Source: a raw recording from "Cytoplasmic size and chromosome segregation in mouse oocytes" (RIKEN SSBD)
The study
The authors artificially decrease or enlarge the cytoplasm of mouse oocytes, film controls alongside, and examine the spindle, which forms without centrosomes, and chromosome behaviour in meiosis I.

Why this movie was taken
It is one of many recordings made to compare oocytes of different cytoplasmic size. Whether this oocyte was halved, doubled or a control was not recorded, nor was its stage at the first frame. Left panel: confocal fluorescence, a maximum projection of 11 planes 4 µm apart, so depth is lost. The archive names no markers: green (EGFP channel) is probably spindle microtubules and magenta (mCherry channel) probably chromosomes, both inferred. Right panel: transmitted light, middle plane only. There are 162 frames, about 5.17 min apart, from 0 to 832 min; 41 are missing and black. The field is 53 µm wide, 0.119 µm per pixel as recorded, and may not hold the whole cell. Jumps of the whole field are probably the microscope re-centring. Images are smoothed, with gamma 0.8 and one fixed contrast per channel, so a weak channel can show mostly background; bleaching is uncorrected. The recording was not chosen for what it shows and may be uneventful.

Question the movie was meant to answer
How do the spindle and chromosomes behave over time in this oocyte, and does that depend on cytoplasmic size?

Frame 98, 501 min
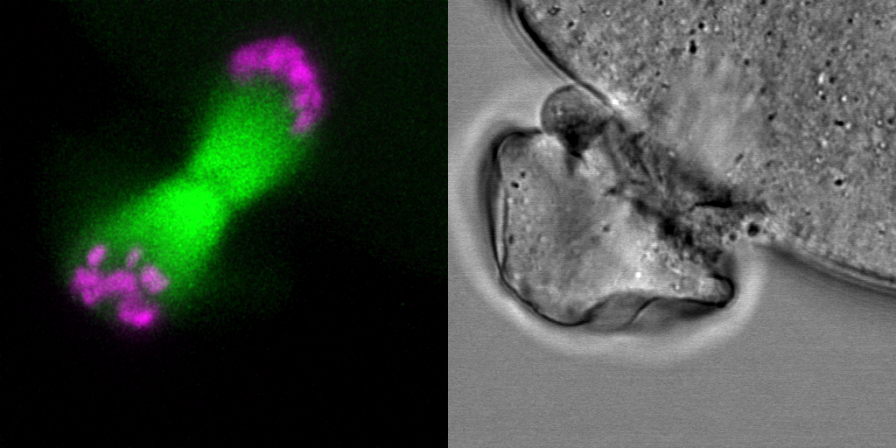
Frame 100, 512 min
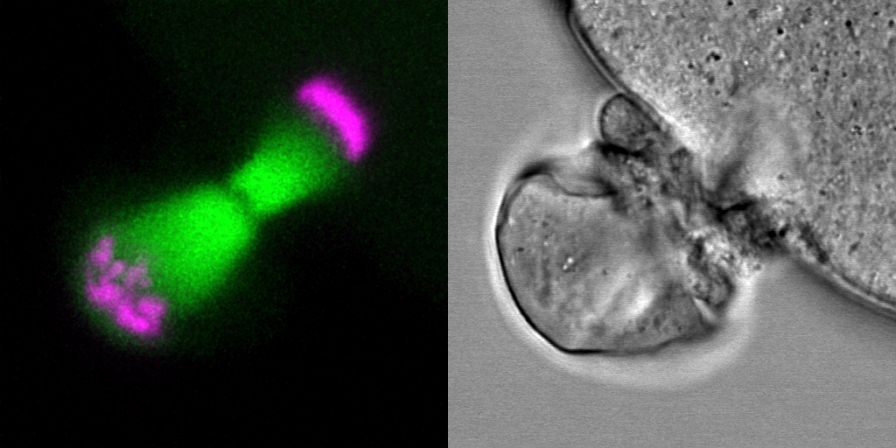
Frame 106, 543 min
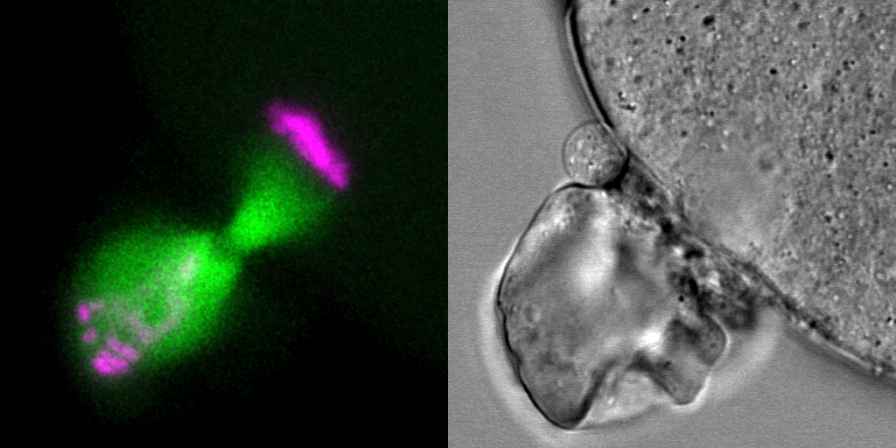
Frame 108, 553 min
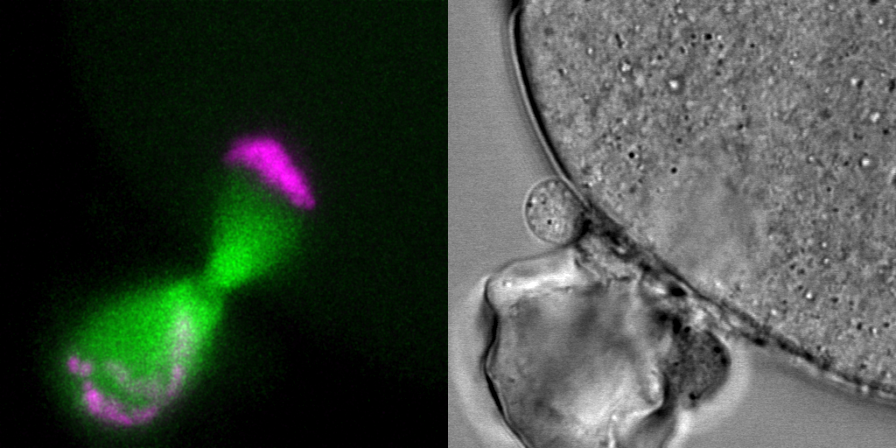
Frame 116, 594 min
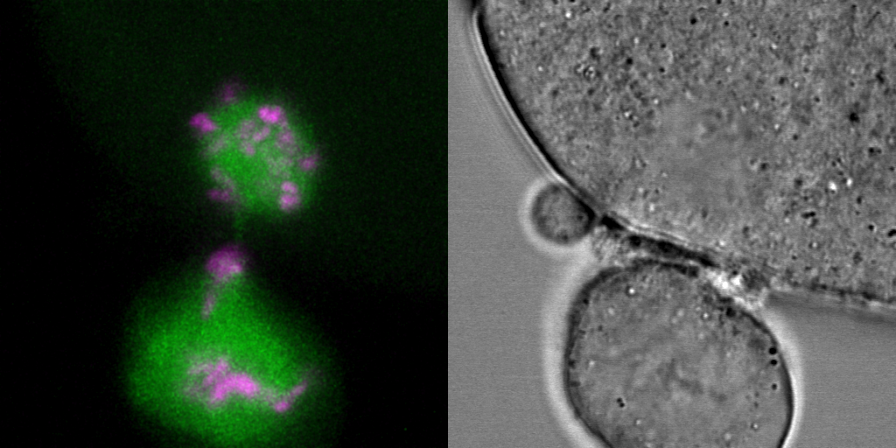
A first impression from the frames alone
In the polar body only, some separated chromosomes appear to travel back to the division site, ending as a knob with a trailing strand. Seen: at 501-512 min the polar-body set sits at the far end of its half-spindle and no laggard is visible between the sets. From 522-543 min chromosome signal reappears along the microtubule mass, and at 553-568 min it forms a limb toward the neck. At 589-594 min a compact knob with a strand behind it lies at the base of the fading microtubule thread to the oocyte. The oocyte set shows no matching return. Inference: chromosomes may lose polar anchorage and be carried along midzone bundles, or dragged as the bridge is dismantled. A chromosome tether to the oocyte set or a hidden laggard is also possible. Simple tilting of a ring explains the limb, but explains a persistent isolated knob less well.

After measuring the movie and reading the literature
Polar-body chromosomes stretch back toward the division site
After the first division of one mouse egg cell, the chromosome set in the discarded polar body stretched and part of it came back to the division site while the egg's own set stayed put; what moved it was not tested.

In mouse meiosis I, the two chromosome sets normally sit at opposite ends of the telophase spindle until the midzone comes apart. In this oocyte, one of four examined, the polar-body set does not stay there. At 501-512 min its nearest edge is 12-14 µm from the neck. By 538 min it is at 5 µm, where it waits, and by about 579 min a knob with a strand lies 2 µm away. The far edge stays put, so the set is stretched, from 12-14 to 19-20 µm, with a partial relaxation between. The oocyte set stays 12-14 µm away until its chromosomes spread round the new spindle from 584 min. Start and end values hold at four thresholds; the timing of the first 15 min does not. Frame 112 is missing, so limb-to-knob continuity is inferred.

Bleed-through is excluded, and a laggard hidden in depth is unlikely. A maximum projection could exaggerate the stretch if a curved or elongated set was first seen end-on; a tilting flat disc could not give it.

The cause is untested. No knob appears in the other three movies. In 2014_1_31_L5 an unstretched polar-body plate swings from 11.6 to 6.9 µm in 15 min while the oocyte plate moves 1.2 µm, but the oocyte plate then follows, so the one-sidedness is brief. In 2014_3_19_L21 nothing returns until the thread is breaking. In 2013_12_19_L3 the polar-body set later lengthens and sheds pieces; its neck distance cannot be measured.

By eye, the three crumpled or folded polar bodies have displaced or distorted sets and the one smooth polar body does not. I therefore lean, at about 45%, to mechanical displacement. Two measurements give no support: frame-to-frame transmitted-light match is no lower in crumpled than in smooth polar bodies, and static variation was high before and after the event in this oocyte, and in L21 before its polar body came into focus. Midzone transport, the first reader's leading idea, remains possible; against it, a comparable midzone in L21 brought nothing back.

The knob opens into several chromosomes, most of which end near the polar-body spindle; no return to the oocyte was seen. Cytoplasmic size is unrecorded and cannot be tested. The source abstract does not mention this; the full text was unavailable. The nearest paper opened, PMC3179692, links cortical shape change to spindle rotation in meiosis II. What is left as new is a one-sided stretch and return in a single oocyte, in a cell destined to be discarded, so interest is modest.

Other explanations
1. Transport along midzone microtubules, or dragging as the bridge is dismantled: about 25%. FOR: the limb runs along a flank of the green mass and the knob ends at the thread base. AGAINST: in L21, with a comparable midzone, nothing returns while it stands; in main the leading edge waits about 5 µm away in frames 105-111. Not excluded; needs severing.
2. Rotation or unfolding of a set plus projection: about 20%. It describes L5 well (width 11-13 µm throughout). AGAINST for main: a rigid flat disc keeps its largest projected width when tilted, yet this rises from 12-14 to 18-20 µm at all thresholds. A curved sheet or elongated strip first seen end-on could still mimic part of the widening. The knob within 2 µm of the neck is harder to explain this way.
3. Hidden laggard: about 5%. The projection spans about 40 µm in depth with the neck in range, and no magenta lies within 10 µm of the neck in frames 98-102 above threshold; the limb does appear dim first, so faint signal cannot be ruled out.
4. Chromosome tether to the oocyte set: about 4%. Gap red at most 16/255 in frames 98-113; a thin DNA thread would be invisible. Oocyte peak counts of 16-18 of an expected 20 leave ploidy undetermined.
5. Bleed-through, splice or drift: about 1%.

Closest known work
PMC3179692 is nearest (passages opened): in mouse meiosis II, cortical protrusion and midzone-induced furrowing rotate the anaphase spindle and extrude the polar body. Same: cortical shape change linked to spindle movement during polar-body formation. Differs: rotation before abscission in meiosis II; the passages read do not describe a PB set stretching or returning to the neck. Left as new: the one-sided stretch and return after separation in meiosis I, in one oocyte.
PMC7125192 (passages opened): low cortical tension misaligns chromosomes; before anaphase and in the oocyte.
PMC3220673 (passages opened): halved oocytes, checkpoint; no such behaviour in passages read.
PMC7253481 (opened by search words only): overlapping authors; nothing relevant found.
PMC4966953 (not opened, listing): cortical forces can drive streaming that moves distant structures; a lead only.

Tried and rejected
Bleed-through: rejected. Drift: cancelled by measuring from the neck. Bad neck calls in a check (L5 frames 95 and 97, L21 frame 87) were not used; a check restricts the neck to the middle of the line. Rigid flat-disc tilt as sole cause in main: rejected by width. Single-threshold artefact: rejected for the end points, not for frames 101-103. Transmitted-light frame-to-frame match as a deformation measure: did not support the favoured cause. Static variation: does not track the event cleanly. L3 neck distances: not attempted, end-on. Oocyte chromosome count: inconclusive. Whole-field spread: mixed both sets, dropped.

